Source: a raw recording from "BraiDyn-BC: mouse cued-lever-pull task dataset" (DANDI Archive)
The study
An open dataset in which 25 water-restricted, head-fixed mice learned over 15 sessions to pull a lever with the right forelimb within 1 s of a tone and hold it for a water drop, during imaging of the whole dorsal cortex.

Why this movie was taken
One of many recordings, collected to relate cortex-wide activity to movement and learning; not chosen for what it shows. Awake male VG1-GC#61 (VGluT1-Cre::Ai162, 128 days), training day 14. GCaMP6s in excitatory neurons reports population calcium, not single cells; wide-field view through intact skull. Olfactory bulbs top, visual cortex bottom, left hemisphere left. Left panel: blue-excited fluorescence, fixed contrast. Right panel: blue minus violet dF/F (reduces blood-flow signal; some remains on vessels), against each pixel's 25th percentile in the clip, -6.2% (black) to +25.5% (white); brighter = more active. Nine raw frames averaged per frame, about 0.3 s each, blurring fast events; 0-59.4 s; no scale. Tones with successful pulls: 3.9, 14.0, 27.5, 54.8 s; water: 4.2, 14.5, 27.9, 55.2 s. Other pulls include 20.4-21.3, 34.7-35.9, 39.5-40.3 and 44.7-45.3 s. Licks and body movement were also logged.

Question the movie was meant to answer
How does activity across the dorsal cortex vary over time and place, and does it relate to tones, pulls, licking, water or body movement?

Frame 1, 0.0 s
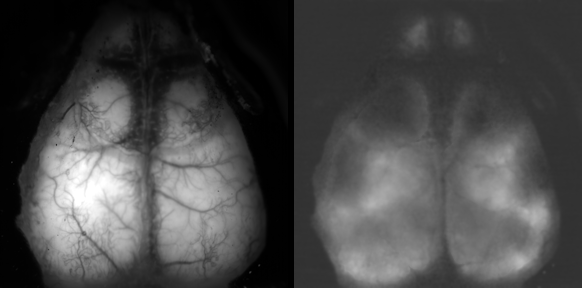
The system is the whole dorsal cortex of an awake mouse, where excitatory neurons carry GCaMP6s, so each patch reports pooled calcium from many cell bodies and their processes, lagging spikes by a few hundred milliseconds. From front to back lie the olfactory bulbs, frontal motor cortex, somatosensory cortex with its limb, trunk and whisker maps, and the retrosplenial and visual areas, with auditory cortex at the lateral edge. These areas are linked by long-range axons, by the callosum across the midline and by loops through the thalamus. A rewarded pull should involve hearing the tone, moving the right forelimb (mainly left motor cortex), feeling the lever and licking; well-practised mice also show broad activation with arousal and movement in other work.

Before the first tone at 3.9 s, the cortex is already active. Calcium is raised in both hemispheres over central somatosensory cortex, probably limb and trunk territory, over a posterolateral band and at the back of visual cortex, while most frontal motor cortex sits near its low reference level apart from a faint medial rim. The olfactory bulbs are also raised, perhaps with sniffing. No pull or lick is logged here and the load sensor averages only 0.1 of its session mean over the first 2 s, so this near-symmetrical pattern is probably the remainder of movement just before the clip, or spontaneous activity, rather than ongoing movement or a one-sided lever command.

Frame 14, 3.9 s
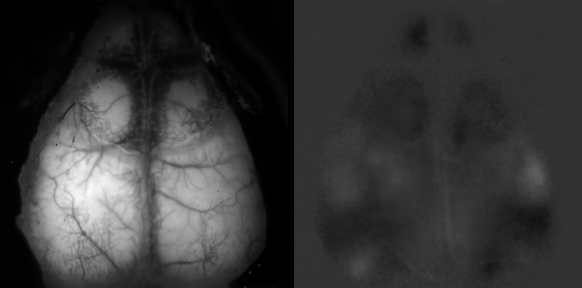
The cortex settles from its widespread active state into a quiet one before the tone. Calcium over central somatosensory and visual areas falls steeply in the first 1 to 2 s, on both sides together. GCaMP6s itself decays over roughly this time, so the excitatory neurons probably cut their firing near or before the start. The load sensor stays almost still (0.1 to 0.3 of its session mean), so any movement behind the opening state had already ended; a brain-wide drop in arousal would also fit. The olfactory bulbs, frontal motor cortex and posterolateral band sink below their reference level, meaning low activity for this clip, not proven inhibition.

One region goes the other way: right lateral somatosensory cortex, probably whisker territory, was low at 0.6 s, rises by 2.7 s, peaks around 3.3 s and is easing now, with a much weaker left counterpart. Left whisker movement or touch could drive it, since neither would load the body sensor much. Because it precedes the tone, it is not a tone response. At tone onset, neither auditory nor left motor cortex has visibly responded, as expected given the indicator's lag.

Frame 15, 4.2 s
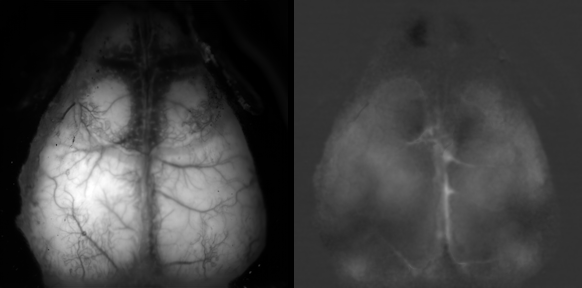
Within about 0.3 s of the tone, excitatory populations across much of both hemispheres become more active. This is the interval of the successful pull, which begins at 4.0 s; water arrives only about now and no lick contact is logged before 4.6 s, so reward and licking are unlikely to be the cause. Calcium rises over lateral frontal cortex, the somatosensory areas and the back of visual cortex. Left central somatosensory cortex is slightly stronger than right, as right-limb movement or touch might produce, but it was already stronger before the tone. The earlier right whisker-territory focus merges into this wider activity.

Medial frontal patches on both sides and the left olfactory bulb stay low, so recruitment is not uniform. The breadth and near symmetry suggest arousal and whole-body movement added to hearing and pulling; averaging hides their order.

The midline sinus and its tributary veins brighten most, but this is not neuronal calcium. Less haemoglobin in a vein absorbs less light, and the tissue shows no measurable sideways shift, so the sinus probably empties briefly as the pull begins. In running mice, draining and meningeal veins likewise lose haemoglobin at movement onset (PMC11931294).

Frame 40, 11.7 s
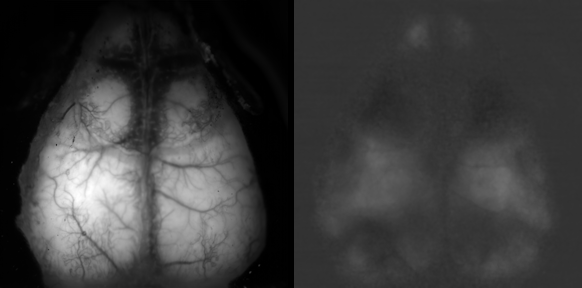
After the water at 4.2 s, the cortex passes from a front-weighted active state to a posterior one, then partly settles. By 5.4 s, excitatory neurons in lateral frontal and somatosensory cortex are strongly active on both sides, with a compact left focus, probably forelimb territory, about 4% dF/F above its right counterpart. The mouse is holding the lever until 6.6 s and licking until 6.3 s, so limb, mouth and posture signals overlap here.

Frontal activity then fades fastest, nearing reference by 7.8 s, while central somatosensory and posterolateral populations stay active and the olfactory bulbs rise. At 9.3 s, just after a brief logged pull at 9.1 s, posterior visual cortex is strong, but frontal motor and lateral somatosensory areas are low, so this short pull does not repeat the frontal pattern. Central somatosensory cortex falls close to reference by about 11 s; it then recovers modestly on both sides, resembling the opening pattern without any tone or pull.

The sinus signal behaves like a switch: it stays high through the hold and has collapsed by 6.9 s, just after release, despite continuing somatosensory activity. It therefore follows the pull, not total cortical activity, fitting a movement-linked venous change.

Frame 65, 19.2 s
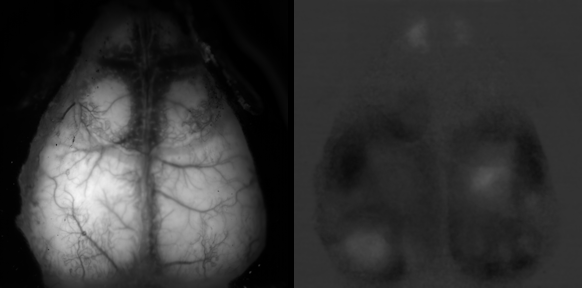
The second trial again takes the cortex from quiet to strongly active, but by a different route. At 12.9 s most areas sit at or below reference; visual cortex then flashes on both sides at 13.2 s and subsides. Frontal motor cortex begins to rise in the frame just before the 14.0 s tone and, with medial posterior and left visual populations, is strongly active by 14.1 s, while central somatosensory cortex is well below reference on both sides. That drop had begun by 13.5 s, before the tone; reduced input or local inhibition could cause it.

The pull runs from 14.2 to 16.2 s. By 14.7 s, with licking starting, central somatosensory cortex has reversed to bilateral activity, while frontal activity weakens from here. Limb feedback and posture probably drive the somatosensory signal, which outlasts the frontal one to 16.8 s. The sinus brightens with the pull's onset and fades as it ends, as in the first trial.

At 18.0 s posterolateral cortex, right stronger, medial frontal patches and olfactory bulbs are active. By 19.2 s mainly right somatosensory and left visual foci remain, with no tone, pull or lick logged and little body movement, suggesting spontaneous activity.

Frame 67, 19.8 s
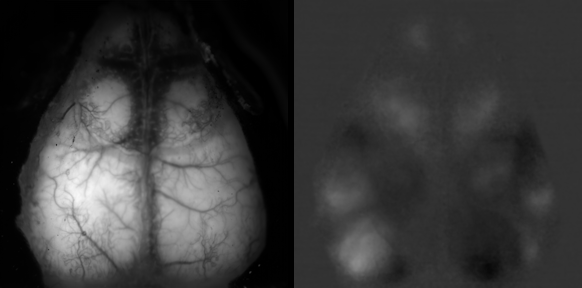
About 0.6 s before the logged pull at 20.4 s, excitatory activity shifts from a few separate foci to a network spanning frontal and posterior cortex. By 19.5 s, calcium rises at the lateral edge behind whisker territory on both sides, probably in auditory or neighbouring association cortex, while lateral somatosensory cortex dips further. By 19.8 s that dip is recovering, both medial frontal motor areas have become active and the right central somatosensory focus has faded.

The near-symmetrical frontal rise could be preparation for the pull, but whisking or arousal would also fit, and nothing here singles out a right-forelimb command. Left lateral and visual populations strengthen most, while right medial visual cortex falls below reference. This asymmetry may reflect one-sided visual input or spontaneous activity.

No tone is recorded here, so the lateral focus near auditory cortex is not a response to the task cue. The load sensor is also low over these 2 s (0.4 of its session mean), so the change precedes any large body movement.

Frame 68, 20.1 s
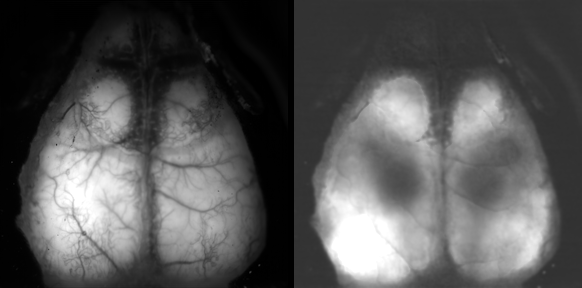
Just before the logged pull at 20.4 s, excitatory populations across most of the dorsal cortex become active together. Within one 0.3 s step, calcium rises steeply in frontal motor cortex on both sides and in posterior cortex, and the cortical average climbs by about 13% dF/F. Left visual cortex exceeds the display range, and the right medial visual area reverses from below reference to active. The spread seen at 19.8 s was thus the leading edge of a near-global event.

Central somatosensory cortex rises least, by only about 5% on both sides, and the olfactory bulbs stay near reference. This resembles the frontal and visual pattern around the 14.0 s tone, yet no tone is recorded here, so that state does not need one; it may accompany preparation, the first movement of the pull or arousal. The bilateral frontal rise is not specific to the right forelimb.

The sinus stays dark, unlike at 4.2 s, so the venous change does not have to accompany the initial neural surge. Spared regions also argue against a simple illumination flash, and the surge is equally large in the fluorescence before blood correction.

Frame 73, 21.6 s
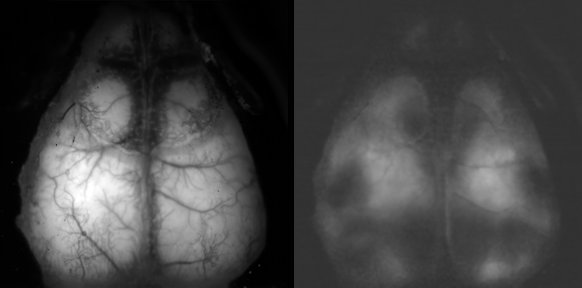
During the logged pull, the cortex switches from the frontal and visual pattern to a central somatosensory one. At 20.4 s the surge collapses, left visual cortex most steeply, roughly halving in 0.3 s. This is fast for GCaMP6s decay; the uncorrected fluorescence falls the same way and the tissue does not shift, so faulty correction or sideways motion did not create the peak, although residual blood absorption may steepen its end. By 21.0 s central somatosensory populations, probably limb and trunk territory, are active on both sides, while medial frontal, lateral somatosensory and much of medial posterior cortex drop. Feedback from limb movement and posture could drive this; the stronger right focus argues against right-forelimb input alone.

The same order followed the 14.0 s tone. No water is given here, so reward is not needed for it; a single lick contact at 21.1 s comes after the switch has begun. A small right posterior visual focus also persists.

The sinus signal starts around 20.4 s, peaks at 20.7 to 21.0 s and has gone by 21.6 s, just after the pull ends at 21.3 s. As in both earlier trials it brackets the pull, favouring a movement-linked venous change over a delayed response to the surge.

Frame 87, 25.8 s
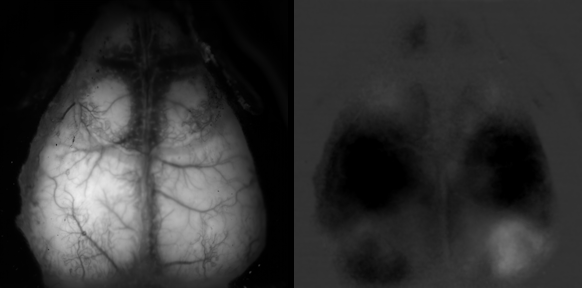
After the pull, the cortex first quietens, then frontal cortex surges with no tone, pull or lick. Central somatosensory activity fades on both sides by 22.8 s, recovers weakly around 23.4 s after a brief logged pull at 23.0 s, then falls again, while visual cortex sinks below reference; the olfactory bulbs brighten briefly at 22.2 s, perhaps with sniffing.

At 24.3 s excitatory populations in anterolateral frontal cortex and a strip along the lateral edge become active on both sides, and at 24.6 s this becomes a strong frontal surge, reaching 13 to 17% dF/F and drawing in the medial frontal areas and small anterior visual foci. These areas probably include orofacial territory, but no lick is logged and body movement is low (0.4 of the session mean), so whisking, an unlogged mouth movement or an internal event is likelier. Unlike the surge at 20.1 s, this one is not followed by somatosensory activity.

By 25.8 s frontal activity has mostly faded and somatosensory cortex lies far below reference on both sides, probably through lost input, local inhibition or both, with some residual blood signal possible. Right visual cortex has meanwhile become active, peaking at 25.5 s, while left remains low, suggesting one-sided visual input or spontaneous activity.

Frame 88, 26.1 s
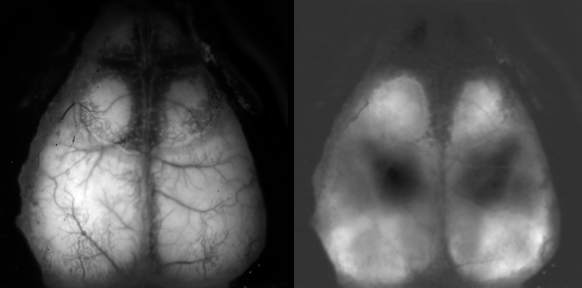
Within one 0.3 s step, excitatory populations in frontal motor and visual cortex become strongly active in both hemispheres, while central somatosensory cortex lags. Calcium rises throughout frontal cortex, and left visual cortex reverses from below reference to join the right. Lateral somatosensory cortex recovers to above reference, but a left central core, probably limb or trunk territory, stays well below it and its right counterpart is near reference. In left posterior cortex the surrounding areas exceed a dimmer centre, perhaps higher visual areas outpacing primary visual cortex.

This repeats the pattern seen around 14.0 s and at 20.1 s, now 1.4 s before the next listed tone and without a listed pull. Neither a rewarded tone nor a listed pull is therefore needed; arousal, unlogged movement or spontaneous synchrony could trigger it. The olfactory bulbs and sinus stay low, arguing against a uniform illumination change. The right visual activity at 25.8 s may have been this event's leading edge rather than one-sided visual input.

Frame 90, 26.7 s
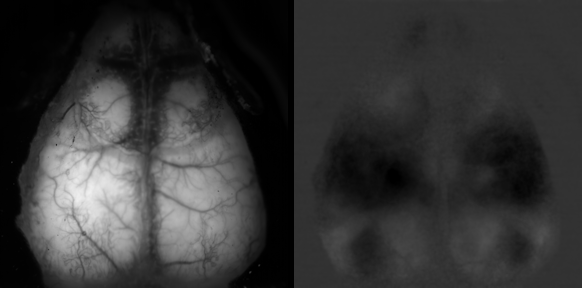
The frontal and visual surge ends almost as abruptly as it began. Calcium has roughly halved in both regions by 26.4 s and is close to reference by 26.7 s, on both sides together. Excitatory firing probably stopped almost everywhere. This is fast for GCaMP6s decay, but the fluorescence before blood correction rises and falls equally fast, so the correction did not create the surge; it looks like a brief, near-synchronous volley.

Somatosensory cortex becomes quieter still. The left central core stays lowest, and the lateral territory, probably whisker and face, falls from above reference to well below it on both sides; a small right central patch is relatively spared. Lost thalamic input or local inhibition could explain this. In posterior cortex, matching low centres, probably primary visual cortex, sit within slightly active surrounds, strengthening the earlier primary-versus-higher-area reading.

After the 20.1 s surge, central somatosensory cortex and the sinus brightened during a pull. Neither does so yet here, without a logged pull, just as after the frontal surge at 24.6 s, suggesting that both depend on movement rather than on the surge itself.

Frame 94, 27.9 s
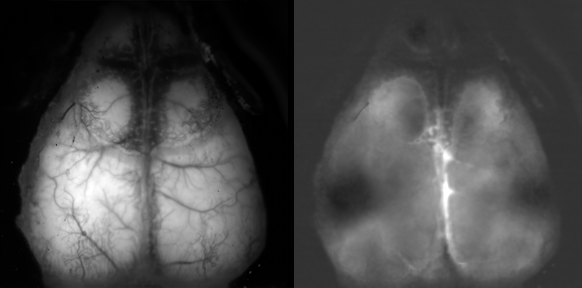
A second frontal and visual activation begins before the tone, then the cortex switches to broad activity during the successful pull. By 27.0 s calcium rises in paired frontal motor patches and lateral visual cortex, and by 27.3 s the visual populations are very active on both sides, near 20% dF/F. The rise starts too early to be a response to the 27.5 s tone; arousal, anticipation or unlogged movement could drive it. The low visual centres seen at 26.7 s become among the brightest tissue, so primary visual cortex probably joins this time.

The pull begins at 27.7 s. Across the tone and pull, visual activity falls while medial posterior and central somatosensory cortex rise to above reference by 27.9 s, probably with limb feedback and posture. Posterolateral somatosensory cortex, perhaps whisker territory, stays low, more so on the left. Water arrives only now and licking has not begun, so neither can explain the earlier spread.

The sinus brightens from 27.6 s, together with the pull rather than with the surge 1.5 s before, repeating the timing of the three earlier sustained pulls and fitting movement.

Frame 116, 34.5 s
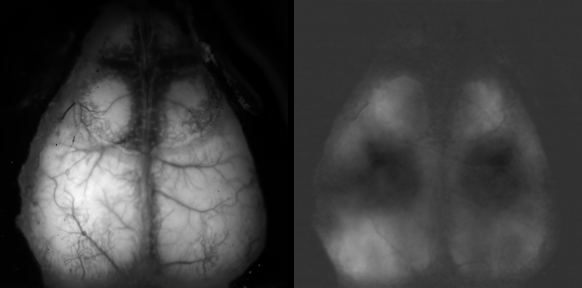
After the water, the cortex moves from broad activation into a sustained somatosensory state, then rebuilds the frontal and visual pattern before another pull. By 29.1 s, central somatosensory populations, probably limb and trunk, are strongly active on both sides while visual cortex falls. The mouse holds the lever to 30.0 s and licks from 28.1 to 29.5 s, so limb, mouth and posture signals overlap. Somatosensory activity persists at 31.2 s, after both have ended, while the load sensor is still high (3.1 over 30 to 32 s), so body movement probably sustains it. The olfactory bulbs have brightened, perhaps with sniffing.

The somatosensory signal has largely collapsed by 32.4 s, as body movement stops. Anterolateral frontal cortex, probably including orofacial territory, is active bilaterally from 32.7 s, although no lick is logged and the body is still. By 34.5 s visual cortex has joined, much more on the left, while central somatosensory cortex lies below reference on both sides. This recalls the 24.3 to 26.1 s sequence, but now comes just before the logged 34.7 s pull, so preparation, early movement or a recurring arousal state are all possible.

The sinus drops as the lever is released at 30.0 s despite strong somatosensory activity, again showing that it does not follow that activity.

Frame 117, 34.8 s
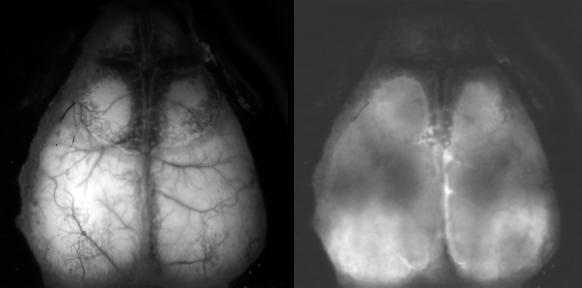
As the logged pull begins at 34.7 s, excitatory populations across nearly the whole dorsal cortex become more active within one 0.3 s step. Visual cortex rises most: the left strengthens and the right largely catches up, although a dimmer right centre, perhaps primary visual cortex, lags its surround. Medial frontal and retrosplenial cortex join on both sides. Central somatosensory cortex reverses from below reference to modestly above it but remains among the least active cortical territory, so limb feedback may only be starting. The rise is again bilateral, fitting arousal and whole-body movement better than a right-forelimb command alone. Licking cannot explain it, since the first contact comes at 35.3 s.

The sinus, dark at 34.5 s, brightens abruptly with the pull, as in every sustained pull so far. The tissue shows no measurable sideways shift and the raw fluorescence over the sinus jumps by about 40%, so a brief emptying of the sinus, leaving less haemoglobin to absorb light, explains it better than a moving brain or added venous blood. The olfactory bulbs barely change, arguing against an illumination flash.

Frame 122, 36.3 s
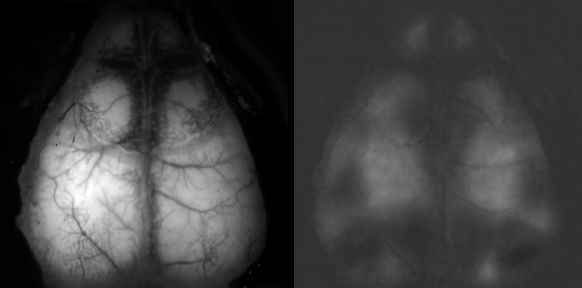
During the logged pull, the cortex hands over from visual to central somatosensory activity, as it did in the 20.4 s pull. Visual calcium falls steeply by 35.1 s, when activity is almost even across the hemispheres. By 35.7 s central somatosensory populations, probably limb and trunk, are the most active on both sides, and they outlast the pull's end at 35.9 s. Limb feedback and posture could drive this, but the near-symmetry again argues against right-forelimb input alone. Licks at 35.3 to 35.6 s, without water, come after the handover has started.

Medial frontal cortex quietens before anterolateral frontal cortex. Posterolateral somatosensory patches, probably whisker territory, drop to near reference on both sides, left first and deepest, so sensory recruitment is selective. A small right posterior visual focus persists, as at 21.6 s, and the olfactory bulbs brighten at 36.3 s, perhaps with sniffing.

The sinus peaks at 35.1 s across both its edges, eases during the hold, then drops sharply as the lever is released and is gone by 36.3 s. This again fits venous emptying at pull onset and refilling at release better than slow blood flow driven by the surge.

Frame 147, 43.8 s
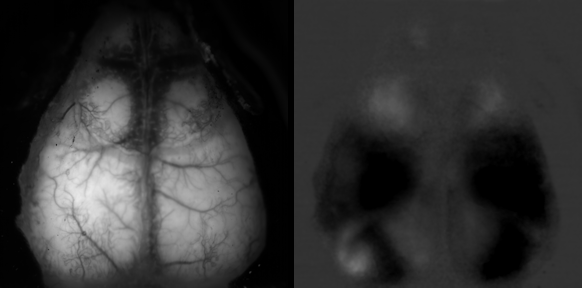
Around the logged pull at 39.5 to 40.3 s, a quiet cortex becomes broadly active, then enters its deepest regional silence so far. Before it, central somatosensory activity fades, visual cortex sinks below reference and weak lateral foci, probably whisker territory, appear on both sides at 38.7 s. By 39.3 s, still before the pull, frontal motor and lateral cortex are active on both sides and right visual cortex reaches about 19% dF/F. During the pull activity shifts to somatosensory cortex, and by 40.2 s a compact left focus, probably forelimb territory, leads its right counterpart by about 4%, fitting right-forelimb feedback. The mouse licks throughout this pull without water, so mouth movement contributes too. The sinus brightens only during the pull.

Most of this is gone by 41.4 s, after the olfactory bulbs brighten. At 42.0 s visual cortex surges on both sides with no logged event, again dimmer at its probable primary centre, and fades within a second. Anterolateral frontal cortex then activates from 42.6 s while somatosensory cortex dips. By 43.8 s much somatosensory and visual cortex is at the display floor, except for a left lateral visual focus; medial posterior cortex stays near reference. Lost thalamic input or local inhibition could cause such selective silence. Body movement is low here, as in the somatosensory silence at 25.8 s.

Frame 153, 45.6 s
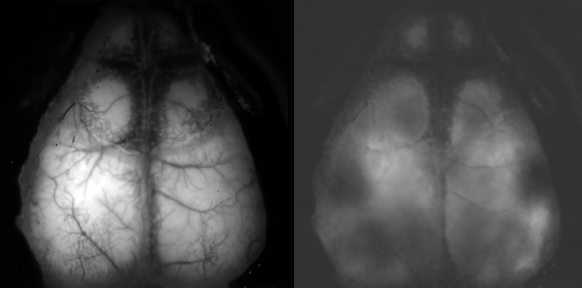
The cortex leaves its silent state through an ordered handover: visual, then frontal, then central somatosensory activity. By 44.1 s, about 0.6 s before the pull, left visual populations surge to near the display limit. The right responds mainly in a lateral patch, and central somatosensory cortex stays far below reference. Frontal motor cortex, already weakly active, strengthens on both sides by 44.4 s as the visual signal starts to ease. This could be preparation or a recurring arousal state, but the left visual lead also allows one-sided visual drive.

During the pull, somatosensory cortex recovers, and by 45.6 s its central territory, probably limb and trunk, is strongly active and almost equal on the two sides, so right-forelimb feedback alone does not explain it. No lick contact is logged, so licking is not needed for this state. Probable whisker territory stays near reference, so recruitment is again selective. A right posterolateral focus persists and the olfactory bulbs brighten.

The sinus brightens at pull onset and fades abruptly by 45.3 s, as the pull ends. Such a brief transient favours a movement-linked venous change over slow blood-flow coupling.

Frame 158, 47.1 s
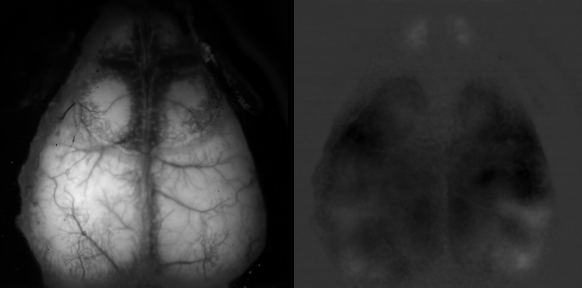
After the pull, the cortex passes from broad somatosensory activity into near-global quiet, shutting down in a regional order. At 45.9 s central limb and trunk territory is near its peak and even on the two sides, as expected from posture and body movement rather than the right forelimb alone. Posterior visual and posterolateral populations rise with it, clearly more on the right. Anterolateral frontal cortex then fades first, leaving paired medial frontal patches and posterolateral foci by 46.5 s. Most of the rest collapses by 46.8 s, and by 47.1 s only weak posterolateral and visual remnants persist, stronger on the right.

Probable whisker territory stayed low throughout, and with lateral frontal cortex it now lies among the deepest lows. At 24.3 and 42.6 s anterolateral frontal cortex activated as other areas quietened; here it falls silent too, so this looks more like a general loss of drive, perhaps as movement or arousal ends, though residual blood signal may deepen it. The olfactory bulbs stay above reference, arguing against dimmer illumination.

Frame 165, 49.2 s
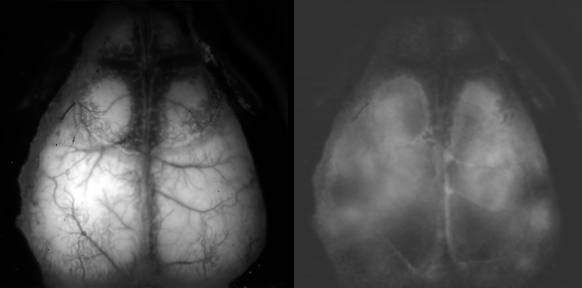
The cortex again climbs out of regional silence, with frontal and visual activity leading central somatosensory activity, as at 44.1 to 45.6 s. No tone or water is given, but the mouse makes a brief pull at 48.5 s, a longer one at 49.2 to 49.7 s, and a lick at 49.4 s. Somatosensory populations first sink further, the right reaching the display floor by 48.0 s, while weak left visual activity persists. By 48.3 s both frontal motor areas and a left visual focus are active together, still before the first pull; the visual focus is strongest at 48.6 s. Central limb and trunk territory takes over by 48.9 s as visual activity eases. At 49.2 s frontal and somatosensory cortex are broadly active on both sides, but medial posterior cortex and paired probable whisker patches stay low.

The near-symmetry suits arousal and whole-body movement, and the frontal lead could be preparation for the first pull. The stronger left visual focus could be one-sided input or a recurring internal state.

The sinus stays dark through the brief pull and brightens, more weakly than before, with the longer one, so it marks sustained pulling rather than the neural surge.

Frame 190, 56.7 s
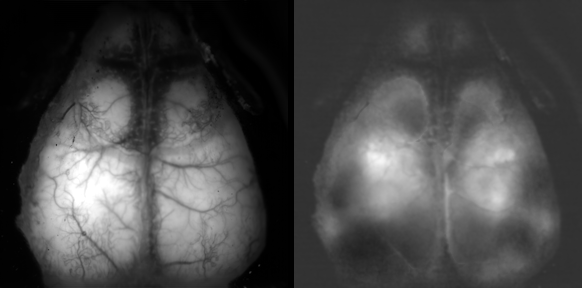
After the 49.2 to 49.7 s pull, the cortex winds down again, then enters strong somatosensory activation around the final rewarded pull. Frontal and central somatosensory activity fades by 51.6 s, leaving posterolateral foci, stronger on the right, while the olfactory bulbs brighten, perhaps with sniffing. By 52.8 s most areas are near reference. A modest surge follows at 53.1 to 53.4 s in visual, lateral and frontal cortex on both sides, with no logged event and an almost still body (0.1 of the session mean), and somatosensory cortex dips below reference after it.

Bilateral somatosensory activity returns by 54.3 s, before the 54.8 s tone, suggesting movement or arousal rather than hearing. At 55.5 s, just after water, central limb and trunk territory is intensely active, especially in a compact left focus, fitting right-forelimb feedback. By 56.7 s the left peak lies farther anterolaterally, probably in forelimb territory, with a smaller right match; visual cortex, especially left, has fallen. The mouse holds the lever to 56.8 s but stops licking at 56.0 s, so paw use and posture can maintain this state without licking. Probable whisker territory stays low.

The sinus rises with the pull at 55.0 s, stays bright through the hold and is fading at its end, so its persistence follows the lever, not a slow blood response to reward.

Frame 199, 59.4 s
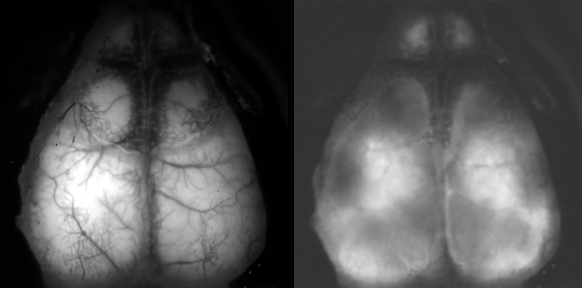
The cortex keeps a sustained somatosensory state well after the water, then widens it into a near-global activation with a logged pull at 59.4 s and the strongest body movement of the clip (4.5 times the session mean over the last 2 s). Frontal activity fades by 57.6 s and the left forelimb focus evens out after lever release at 56.8 s, leaving central limb and trunk populations and posterolateral foci active on both sides while the olfactory bulbs brighten. Licking ended at 56.0 s and the load sensor stays high, so posture and body movement probably sustain the rest.

Medial frontal strips rise by 58.8 s, before visual cortex activates strongly, especially along its posterior and lateral borders, by 59.4 s. Their dimmer interiors may again mean that higher visual areas outpace primary visual cortex. Central somatosensory cortex strengthens too, so this surge, unlike those at 44.1 and 48.3 s, does not emerge from somatosensory silence and lacks a visual lead. Vigorous whole-body movement, with the pull part of it, is the likeliest drive. Left whisker territory remains low.

The sinus is back to the level of its surroundings by 57.0 s despite persistent somatosensory activity, and rises only slightly above them with the final pull, again separating it from cortical activity.

